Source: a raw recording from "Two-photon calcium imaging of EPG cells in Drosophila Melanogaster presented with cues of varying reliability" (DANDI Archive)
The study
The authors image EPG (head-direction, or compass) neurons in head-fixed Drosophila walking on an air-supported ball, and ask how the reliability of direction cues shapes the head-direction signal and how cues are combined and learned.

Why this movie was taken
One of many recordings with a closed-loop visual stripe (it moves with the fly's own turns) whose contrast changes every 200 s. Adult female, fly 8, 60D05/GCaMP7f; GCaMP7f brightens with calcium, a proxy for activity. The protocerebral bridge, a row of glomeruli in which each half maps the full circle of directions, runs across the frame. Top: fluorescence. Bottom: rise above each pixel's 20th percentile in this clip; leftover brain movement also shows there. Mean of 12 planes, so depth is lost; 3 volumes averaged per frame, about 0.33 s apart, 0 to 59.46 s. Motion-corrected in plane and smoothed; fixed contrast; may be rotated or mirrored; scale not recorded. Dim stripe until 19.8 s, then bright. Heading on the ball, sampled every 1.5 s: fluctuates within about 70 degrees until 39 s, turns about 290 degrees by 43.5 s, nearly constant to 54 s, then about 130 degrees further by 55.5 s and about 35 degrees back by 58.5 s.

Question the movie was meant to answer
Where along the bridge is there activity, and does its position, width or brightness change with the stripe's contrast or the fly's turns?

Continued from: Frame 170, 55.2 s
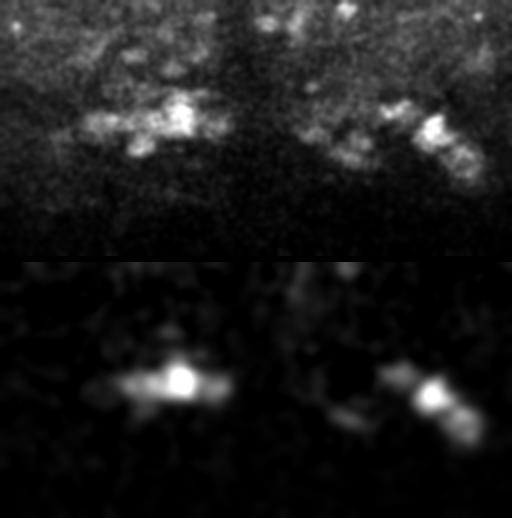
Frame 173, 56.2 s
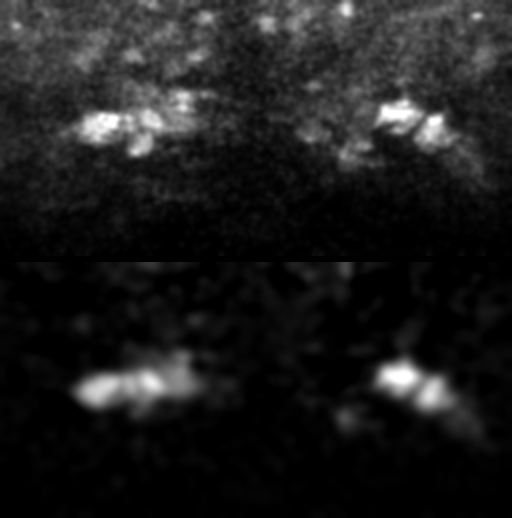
The compass pauses, then reverses as the fly probably turns partway back. Both EPG bumps hold through 55.5 s, when the second half's medial flank is still fading. By 55.9 s activity spreads laterally in the first half and the second half's medial neighbour strengthens. By 56.2 s the first half's former peak and the glomerulus nearer the midline have weakened, leaving the strongest activity in two more lateral glomeruli. In the second half, the peak has moved one glomerulus toward the midline and the outermost has fallen to a weak remnant.

The direction fits the recorded return, with drive passing to the opposing PEN population. The centre of activity moves by 0.7 to 0.9 of a glomerulus, about 35 degrees, which matches the 31 degrees the fly is recorded turning back by 57.0 s.

The first bump dims and broadens to about three glomeruli while the second stays compact, probably because slow GCaMP7f decay and blending leave a trail, with sampling differing between halves. The stripe is unchanged, so contrast explains neither.

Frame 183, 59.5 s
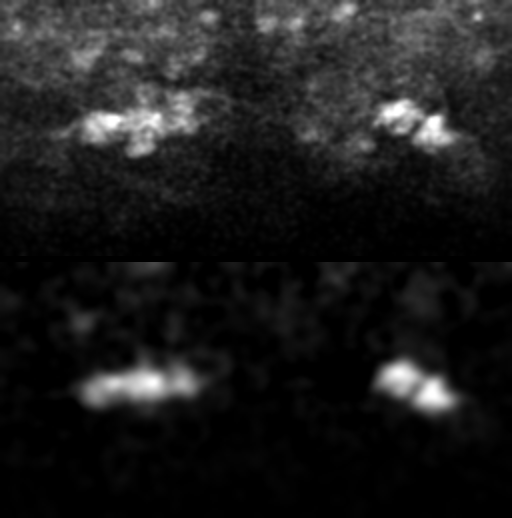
The compass settles at its new heading with small adjustments. At 56.5 s EPG calcium falls in the first half's lateral glomerulus and rises in its medial ones, while the second half's peak passes one glomerulus laterally, a partial swing back of about half a glomerulus. From then on both bumps waver by up to about half a glomerulus, outward at 57.5 and again near 59.1 s, and end almost where they stood at 56.2 s. This resting place, about one glomerulus short of the turn's extreme, fits the roughly 35-degree recorded return. Wavering this small could be minor turns, drift or correction by the stripe.

The first bump still spans about three glomeruli and the second two after seconds of little net movement, so the blending and decay I invoked at 56.2 s cannot be the main cause; position along the map and uneven sampling are likelier. Across this clip, bump position follows the large turns. The brighter stripe produces no consistent change in width or amplitude, but the bump's relation to recorded heading, which slipped under the dim stripe, has been steadier since it brightened.

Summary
EPG neurons hold the fly's heading as one calcium bump on the ellipsoid body ring, which the protocerebral bridge repeats once per half (PMC9477501). Throughout the clip the two bumps moved together, toward the midline in one half and away from it in the other. Under the dim stripe they followed small turns but also slipped: their offset from recorded heading changed by about 150 degrees between 0 and 16.5 s, most of it by 4.5 s. As the stripe brightened they moved back by roughly 65 degrees without a matching turn (19.6–21.6 s), and from 22.5 to 39 s kept a nearly constant offset. Both bumps dimmed at 10.1–11.1, 25.5 and 38.2–38.6 s. From 39.2 s they rotated with the roughly 290-degree turn, crossed the map's ends around 41–42.5 s, and held a nearly steady, weak position through 54.2 s. By 54.9 s they had jumped two to three glomeruli with the next turn, then by 56.2 s came back by about the 35 degrees the fly turned back. PEN neurons probably drove the movements, while recurrent excitation and visual input probably maintained the bump; none of these inputs was imaged.

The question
Mostly answered for position, partly for width and brightness. Activity nearly always occupied one group of about two to four glomeruli per half (0.0, 7.2, 31.4, 59.5 s), except when it split across the map's ends (41.2–42.5 s). Position follows the large turns (39.2–45.1 and 54.2–55.2 s) and, from sample to sample, the small ones under both contrasts (correlation about -0.9, the sign reflecting the map's direction). What differs is stability: the bump-to-heading offset scattered by about 45 degrees (SD) under the dim stripe, or about 20 after the first 4 s, but by about 9 degrees from 22.5 to 39 s. This fits a clearer stripe re-anchoring a drifting compass. However, it is one transition, the first step began about as the contrast changed, and a second fly in the same protocol had a similarly steady offset under both contrasts. Brightness was higher on average when the fly turned more (rank correlation about 0.5), but fell during part of the largest turn (40.8 s). Width varied with position along the bridge and sometimes with movement. Brightening the stripe gave no consistent change in amplitude; the second bump was slightly narrower afterwards (about 2.0 to 1.7 glomeruli at half maximum), within its scatter. The display clips the brightest glomeruli, which limits amplitude comparisons.

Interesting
1. The compass appears to drift under the dim stripe and lock under the bright one. The position shift near 20 s without a matching turn is clear; visual re-anchoring is the likeliest cause. Repeating the contrast step many times, aligned to heading sampled at the imaging rate, and checking whether the bump returns to the same offset each time would test it.

2. Bump strength falls in both halves while position roughly persists (10.1–11.1, 25.5, 38.2, 48.7 s), each time with recorded heading constant to within about 2 degrees. Spots elsewhere in the view do not dim in parallel, so a depth shift is unlikely. Amplitude may be controlled separately from heading, by turning or walking. Aligning amplitude to forward and turning speed would tell.

3. Cell-body-like spots above the bridge brighten selectively as the bump passes (1.3–2.0, 40.5–42.5 s) while other spots stay nearly constant, and one brightens on both visits to a similar bump position. This is probably heading-tuned somatic calcium in EPG cells, with fair confidence. Single-plane imaging of somata over several full rotations would confirm it. The halves also differ in apparent width for the same heading, reversing with position (7.2 versus 31.4 and 59.5 s), probably through uneven sampling.

